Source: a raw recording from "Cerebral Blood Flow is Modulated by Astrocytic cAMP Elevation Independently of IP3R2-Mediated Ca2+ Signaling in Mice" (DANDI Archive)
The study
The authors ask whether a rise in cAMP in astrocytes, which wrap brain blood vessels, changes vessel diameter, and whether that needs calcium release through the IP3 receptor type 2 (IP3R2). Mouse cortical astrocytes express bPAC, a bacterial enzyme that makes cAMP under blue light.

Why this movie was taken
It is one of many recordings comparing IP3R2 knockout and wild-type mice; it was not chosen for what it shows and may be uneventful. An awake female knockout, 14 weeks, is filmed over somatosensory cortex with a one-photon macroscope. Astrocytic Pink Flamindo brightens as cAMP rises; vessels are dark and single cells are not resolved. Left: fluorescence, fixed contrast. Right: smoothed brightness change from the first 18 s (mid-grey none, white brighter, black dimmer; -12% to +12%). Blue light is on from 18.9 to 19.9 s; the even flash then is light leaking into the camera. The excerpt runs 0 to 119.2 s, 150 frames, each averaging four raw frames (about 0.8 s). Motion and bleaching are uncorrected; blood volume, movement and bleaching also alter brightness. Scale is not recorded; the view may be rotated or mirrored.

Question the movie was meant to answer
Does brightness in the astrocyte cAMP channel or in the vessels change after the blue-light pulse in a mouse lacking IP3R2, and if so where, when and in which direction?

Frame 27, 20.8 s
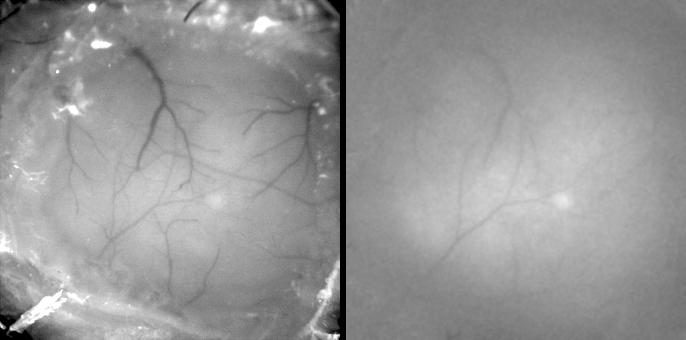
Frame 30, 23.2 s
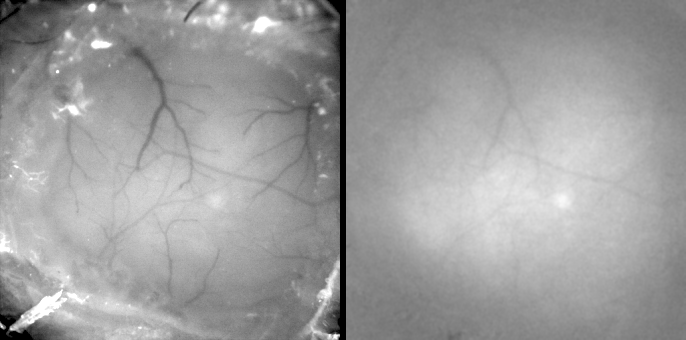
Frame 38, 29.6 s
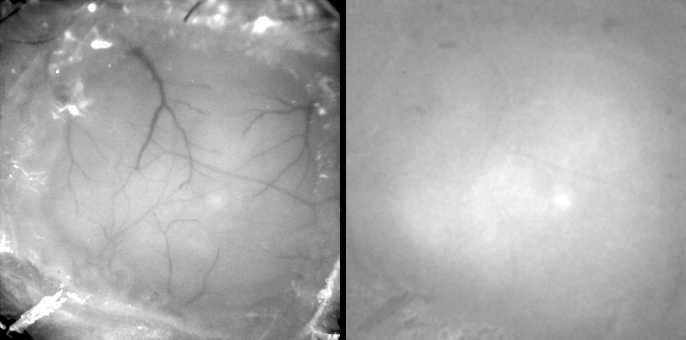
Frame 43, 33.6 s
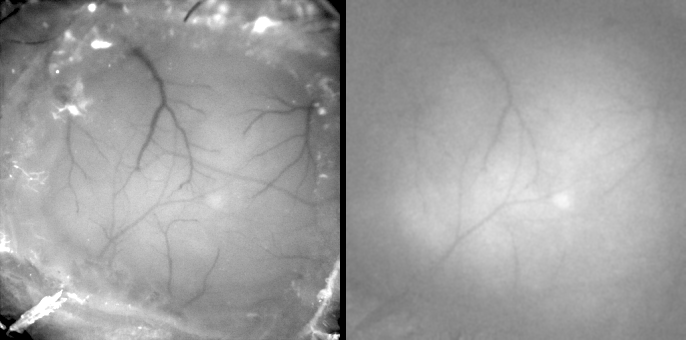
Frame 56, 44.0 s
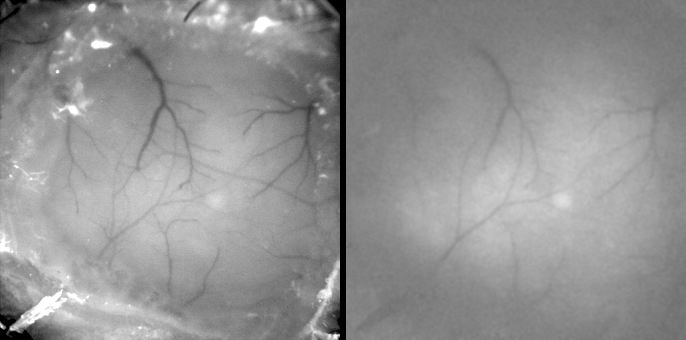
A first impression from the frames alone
The probable arteriolar arbor makes its deepest darkenings while astrocytic cAMP is high, as discrete recurring events and not a sustained dilation. Seen: the same whole arbor darkens sharply at 20.8, 33.6 and 44.0 s and nearly vanishes between events. All three are deeper than the swings before the pulse and well over twice as deep as the one at 104.8 s, after the glow has gone. Inference: cAMP, or the blue light, may enlarge spontaneous vasomotor swings without moving mean diameter, which a mean-diameter measure would miss. Established: a sensor-free vessel looks darker in brighter tissue, so part of the added depth is contrast; however, the branch almost disappears at 30.4 and 40.8 s with the glow still strong, so a static contrast effect cannot make the events. One trial and only a few events cannot exclude chance or arousal.

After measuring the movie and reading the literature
Three brief vessel darkenings, not repeated elsewhere
After a light pulse that raised cAMP in astrocytes, one small artery-like tree in one mouse briefly darkened three times, but clusters like this appeared in none of five other recordings, including a second one of the same mouse, so ordinary spontaneous or arousal-related vessel activity is the likelier account, although its cause was not tested.

The tests that would settle the cause (pupil, locomotion, blue light without bPAC, two-photon diameter) cannot be run on these files. The one testable prediction, more vessel variance in each glow, failed to produce clustered events in 5 of 5 other movies.

In this knockout mouse a 1 s blue pulse raised astrocytic cAMP brightness for about 40 s. During that glow a slender oblique vessel and its branches darkened at 20.8-21.6, 33.6 and 43.2-44.0 s. The darkenings are real. Relative to adjacent tissue the branch fell by 0.8-0.9% and returned to baseline between the later events while tissue was still bright; its raw trough went from about -1.4 to -2.3%. The branches move together, other trees join, and the crossing vein does not. Shift was at most 0.08 px and bone sharpness was unrelated, so motion, focus and static contrast are unlikely. I infer brief dilation or extra blood volume; diameter is not resolved.

The description is overstated in places. As drops from neighbouring frames the events are 1.3-1.9 times the late one. Across vessel patches the glow is only 1.18 times as variable as the 18 s before the pulse, and a coherent event also begins at frame 17. Fork and right tree stay darker on average through the glow, part of which may be contrast.

Variance does rise in this glow against the rest (oblique branch 1.84, p=0.013; patches 1.47, p=0.03), and still does without the first event, but the window was chosen after the events were seen. The same mouse's second recording shows SD 0.15 before and during. Across five movies, three knockout and two wild type, medians are 1.02-1.07, p 0.18-0.40, with no coherent events. Two results go against my reading: all five medians lie slightly above 1, and coherent events are absent elsewhere at all times, so they are not everyday background either. State dependence or a few-percent effect remains possible.

Processing is unlikely to have made the events: the unsmoothed left panel repeats them. Four-frame averaging blurs events shorter than 0.8 s, and the excerpt uses raw frames 231-830 of 1600 with 18 s of baseline, so their usual frequency is unknown and apparent clustering could come from excerpting.

Nearest opened paper, PMC10487464: blue light dilated arterioles in control mice, conceivably by startle, and diameter variability over 10 min was unchanged. Shadow imaging of vasomotion is published (PMC11023696). The source paper was not readable beyond its record. Overall: a real event in one trial, not evidence that cAMP enlarges vasomotion.

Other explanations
1) cAMP enlarges vasomotor swings: predicts raised SD in every glow. Against: no clustered events in 5 of 5 other movies, including the same mouse. For: 5 of 5 medians are 1-12% above 1. About 6%.
2) Direct effect of blue light on vessels: could explain 20.8 s but poorly 33.6 and 44.0 s; same light in the same mouse gave none. About 5%.
3) Contrast: brighter tissue can add slow shading and perhaps the few-percent rise in ratio, but dividing by flanking tissue leaves the events, and the branch returns to baseline at equal glow. About 4%.
4) Movement or focus: shift at most 0.08 px, bone sharpness unrelated, vein not co-varying; weak correlations with one shift axis (0.29) and rim sharpness (-0.34) keep it above zero. About 5%.

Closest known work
Nearest opened: PMC10487464: awake mice, thinned skull, macroscope, blue LED, but an astrocytic Gq receptor instead of bPAC and labelled plasma instead of a cAMP sensor. Arterioles were recognised partly by spontaneous diameter changes; light gave transient dilation in controls (17.9%) and opsin mice (14.5%), conceivably startle, with a direct light effect not excluded; coefficient of variation of diameter over 10 min before and after stimulation was unchanged. Differs: no cAMP rise; variance not taken inside a seconds-long window. Left as new: only the timing of three events within one cAMP glow, which did not repeat.
PMC11023696 (passages opened): spontaneous vasomotion in awake mice, and vessel 'shadow' readout in parenchymal fluorescence including astrocytic YFP. Same readout; no cAMP.
PMC7758068 (abstract only): blood volume and arteriole diameter vary with arousal state; no optogenetics.
PMC4468581 (abstract only): astrocytic ChR2 gives a fast transient flow rise in anesthetised mice; different actuator.
PMC5544736 (abstract only): Pink Flamindo with photoactivated cyclase; different question.

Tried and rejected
Tissue-contrast correction by ratio left the events intact. Shift and sharpness of window and bone. A shifted-mask null gave only one valid placement, so vessel-free strips replaced it. A principal-component arterial trace showed no consistent rise across movies, though it marked frames below -0.45 in the glow of wild type rec_16130288 (5 frames, against 2 before, 5 at 45-75 s and 3 late). A spectrum was too short to establish a rhythm. Repeating the test on the unsmoothed left panel and without the first event changed nothing. No sensor-only, no-bPAC, pupil or locomotion data. Searches for cAMP-enlarged vasomotion found nothing specific.

